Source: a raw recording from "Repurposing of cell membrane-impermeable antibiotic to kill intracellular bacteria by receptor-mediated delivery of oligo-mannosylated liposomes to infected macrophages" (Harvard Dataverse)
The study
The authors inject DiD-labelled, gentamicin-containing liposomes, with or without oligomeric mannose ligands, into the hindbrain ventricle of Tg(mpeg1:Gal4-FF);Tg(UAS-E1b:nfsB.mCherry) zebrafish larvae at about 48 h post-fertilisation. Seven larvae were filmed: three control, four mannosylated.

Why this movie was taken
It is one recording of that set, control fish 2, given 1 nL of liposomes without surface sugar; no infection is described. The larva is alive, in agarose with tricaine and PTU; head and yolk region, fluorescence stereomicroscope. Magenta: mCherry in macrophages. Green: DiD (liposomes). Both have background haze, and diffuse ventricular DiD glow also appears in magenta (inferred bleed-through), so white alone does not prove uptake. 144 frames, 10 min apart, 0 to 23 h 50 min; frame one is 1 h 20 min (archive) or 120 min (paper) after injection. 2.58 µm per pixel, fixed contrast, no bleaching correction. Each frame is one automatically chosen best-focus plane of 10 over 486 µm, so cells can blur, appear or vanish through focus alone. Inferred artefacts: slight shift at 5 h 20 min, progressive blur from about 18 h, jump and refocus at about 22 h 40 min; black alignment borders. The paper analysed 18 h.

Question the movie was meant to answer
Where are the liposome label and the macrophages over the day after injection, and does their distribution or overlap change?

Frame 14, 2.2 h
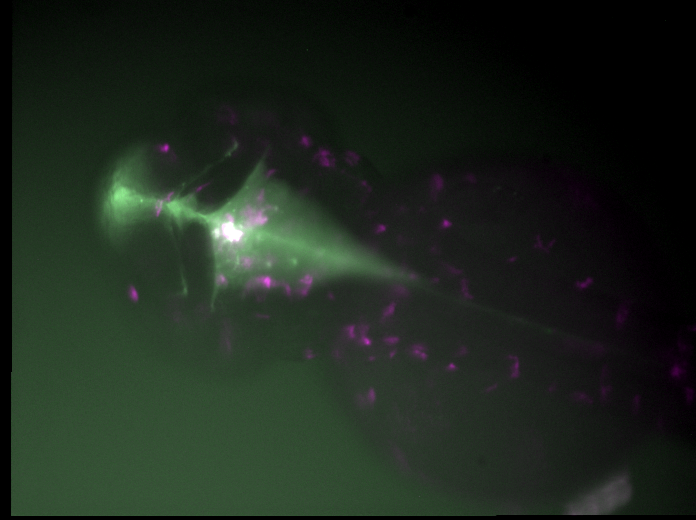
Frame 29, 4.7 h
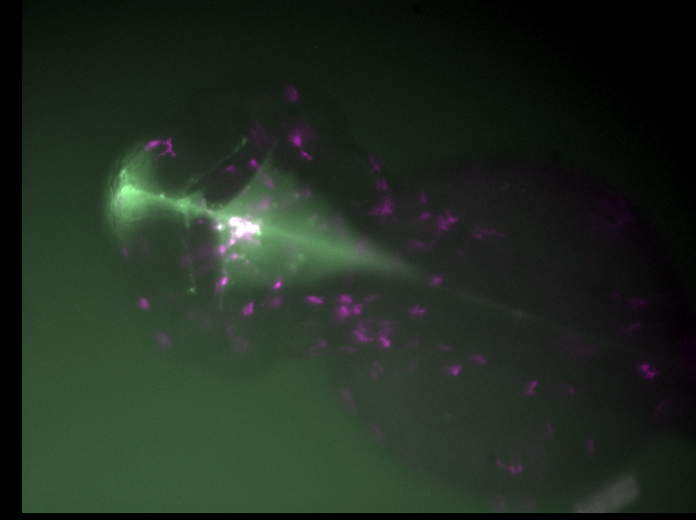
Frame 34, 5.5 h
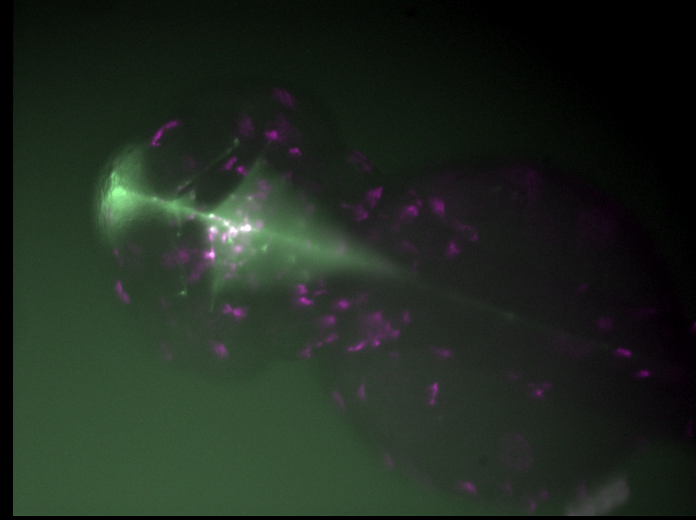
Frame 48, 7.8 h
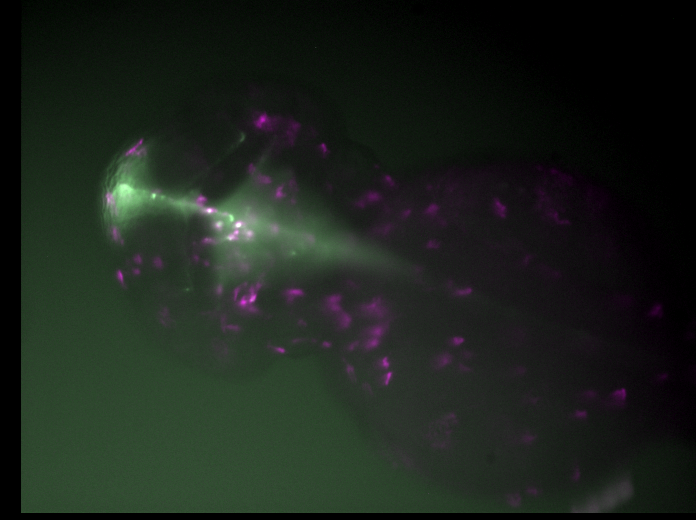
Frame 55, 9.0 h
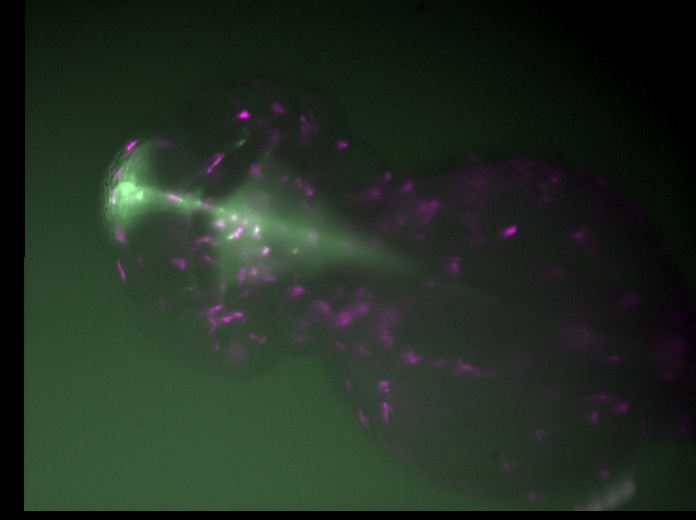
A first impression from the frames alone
DiD-associated macrophage bodies repeatedly cluster and separate. Seen: the bodies are compact by 1.7 h, beaded at 5.5 h, separate at 7.3-9.5 h, compact at 10.0-12.2 h, separate at 13.5-15.5 h and compact again at about 16.8-17.3 h. The distinct bodies at 7.3-9.5 h and 13.5-15.5 h and the compact mass at 10.8-12.2 h occur while nearby tissue and forebrain texture remain reasonably sharp, so focus alone is a poor explanation for that cycle. Inference: macrophages may adhere transiently around shared material, hand it over, or swarm and disperse. The intervals are too few and uneven to call it periodic.

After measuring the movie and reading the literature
Brain macrophages gather into clumps, then separate
In one live zebrafish larva injected with fat-bubble particles, separate particle-carrying macrophage bodies in the hindbrain drew together within about 30 minutes into one clump that lasted roughly three hours and then broke up again, with no infection described.

What is missing comes first. Whether these macrophages touch, rather than overlap at different depths, needs full-depth stacks and a membrane or nuclear marker; why they gather needs uninjected or buffer-injected larvae. Neither was available, and spacing between bodies, the measure proposed by the first reader, did not differ between the states.

What is seen is one complete cycle in one larva. At about 7.3-9.5 h the hindbrain ventricle of control fish 2 contains separate mCherry bodies with DiD spots. At 9.7 h thin mCherry links appear, and about three of five bodies become one mass by 10 h. It lasts to about 12.3 h, turns lobed, and is separate bodies by 13.5-14 h. Largest connected mCherry area runs 320, 1412, 486 um2 at a high threshold; at the lowest threshold, where haze joins objects, the first rise is absent.

Could the image processing have made this? Each frame is one chosen widefield plane, so depth overlap could imitate contact and remains the main rival. Blur alone could not: blurred separated frames lose the bright area altogether. Saturation hides the inside of the mass, but does not bring bodies together. Bleed-through is unlikely, since DiD stays in puncta while mCherry fills the mass. Bright mCherry rises during the compact phase, so arriving cells may add to it.

An earlier mass also assembles and loosens, strongly saturated. The claimed 17 h compaction is not confirmed: the image is dimmer and blurred, bodies lie at the box edge, and several lumps remain. So the observation is partly confirmed.

Of five other movies opened, fish 1 clearly shows a mass building and breaking up, fish 3 and fish 6 are suggestive, and two were seen only in overview. These are judgements by eye; the automated measure failed. Re-gathering at one place is seen in fish 2 only. Fish 1's mass holds little visible DiD, so shared liposome material is not established as the cause. Handover is untested.

The nearest paper opened, PMC6091969, reports tight, dynamic macrophage clusters around fungal spores that persist for days; PMC9503817 reports aggregation over a brain stab. What is left as new is break-up within hours, with one re-gathering, where no infection is described. The source paper could not be read; its record is silent. This is a new case of a known kind, on few events.

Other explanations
1) Macrophages at different depths overlapping in projection while crawling (about 17%): cannot be excluded from one widefield plane; disfavoured by persistence and the link-and-contract sequence.
2) One or two large macrophages contracting and spreading, the beads being parts or phagosomes (about 10%): bodies tens of micrometres apart move separately, but there are no nuclei.
3) Focus or blur alone (about 5% for the complete cycle): blur test and sideways motion speak against it; it explains much of the apparent 16.8-17.3 h compaction.
4) Display saturation alone (about 3% for the complete cycle): it merges the interior of both masses, but does not move separate bodies together at frames 58-61.
5) DiD bleed-through: unlikely, as mCherry fills the mass at 10-13 h while DiD is puncta.
On cause, a separate matter: response to puncture, dead cells or debris is as open as response to liposomes.

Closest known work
Nearest opened: PMC6091969 (passages), macrophage clusters around Aspergillus spores in larval zebrafish: tight, 'persistent, and dynamic', from 1 day and lasting five days, membranes directly opposed; one or more extruded from the hindbrain. Same: macrophages clustering at injected material in larvae. Differs: live fungus, imaged daily, persistent clusters. Left as new: break-up within hours, and one re-gathering, without described infection.
PMC9503817 (opened, passages): macrophages/microglia pack into a honeycomb on a stabbed larval brain. Same: aggregation without infection; injection is also a puncture. Differs: wound-sealing sheet; no repeated release in the passages read.
PMC6746390 (not opened; abstract opening): conidia pass from neutrophils to macrophages with tethering; different cells and cargo.
PMC11928655 (not opened; abstract opening): mouse peritoneal macrophages temporarily held in aggregates after LPS; so temporary aggregation is known elsewhere.

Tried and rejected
Chain registration on DiD drifted by over 30 px and its measures were dominated by haze. A fixed box replaced it, at the cost of clipping late frames. Nearest-neighbour distance, peak count and DiD area did not track the states. Automated cross-fish cluster area failed through haze. My earlier argument that nearly constant total mCherry shows gathering without recruitment is withdrawn: the mass is saturated and brighter signal rises. Handover and splitting of DiD puncta not testable here.

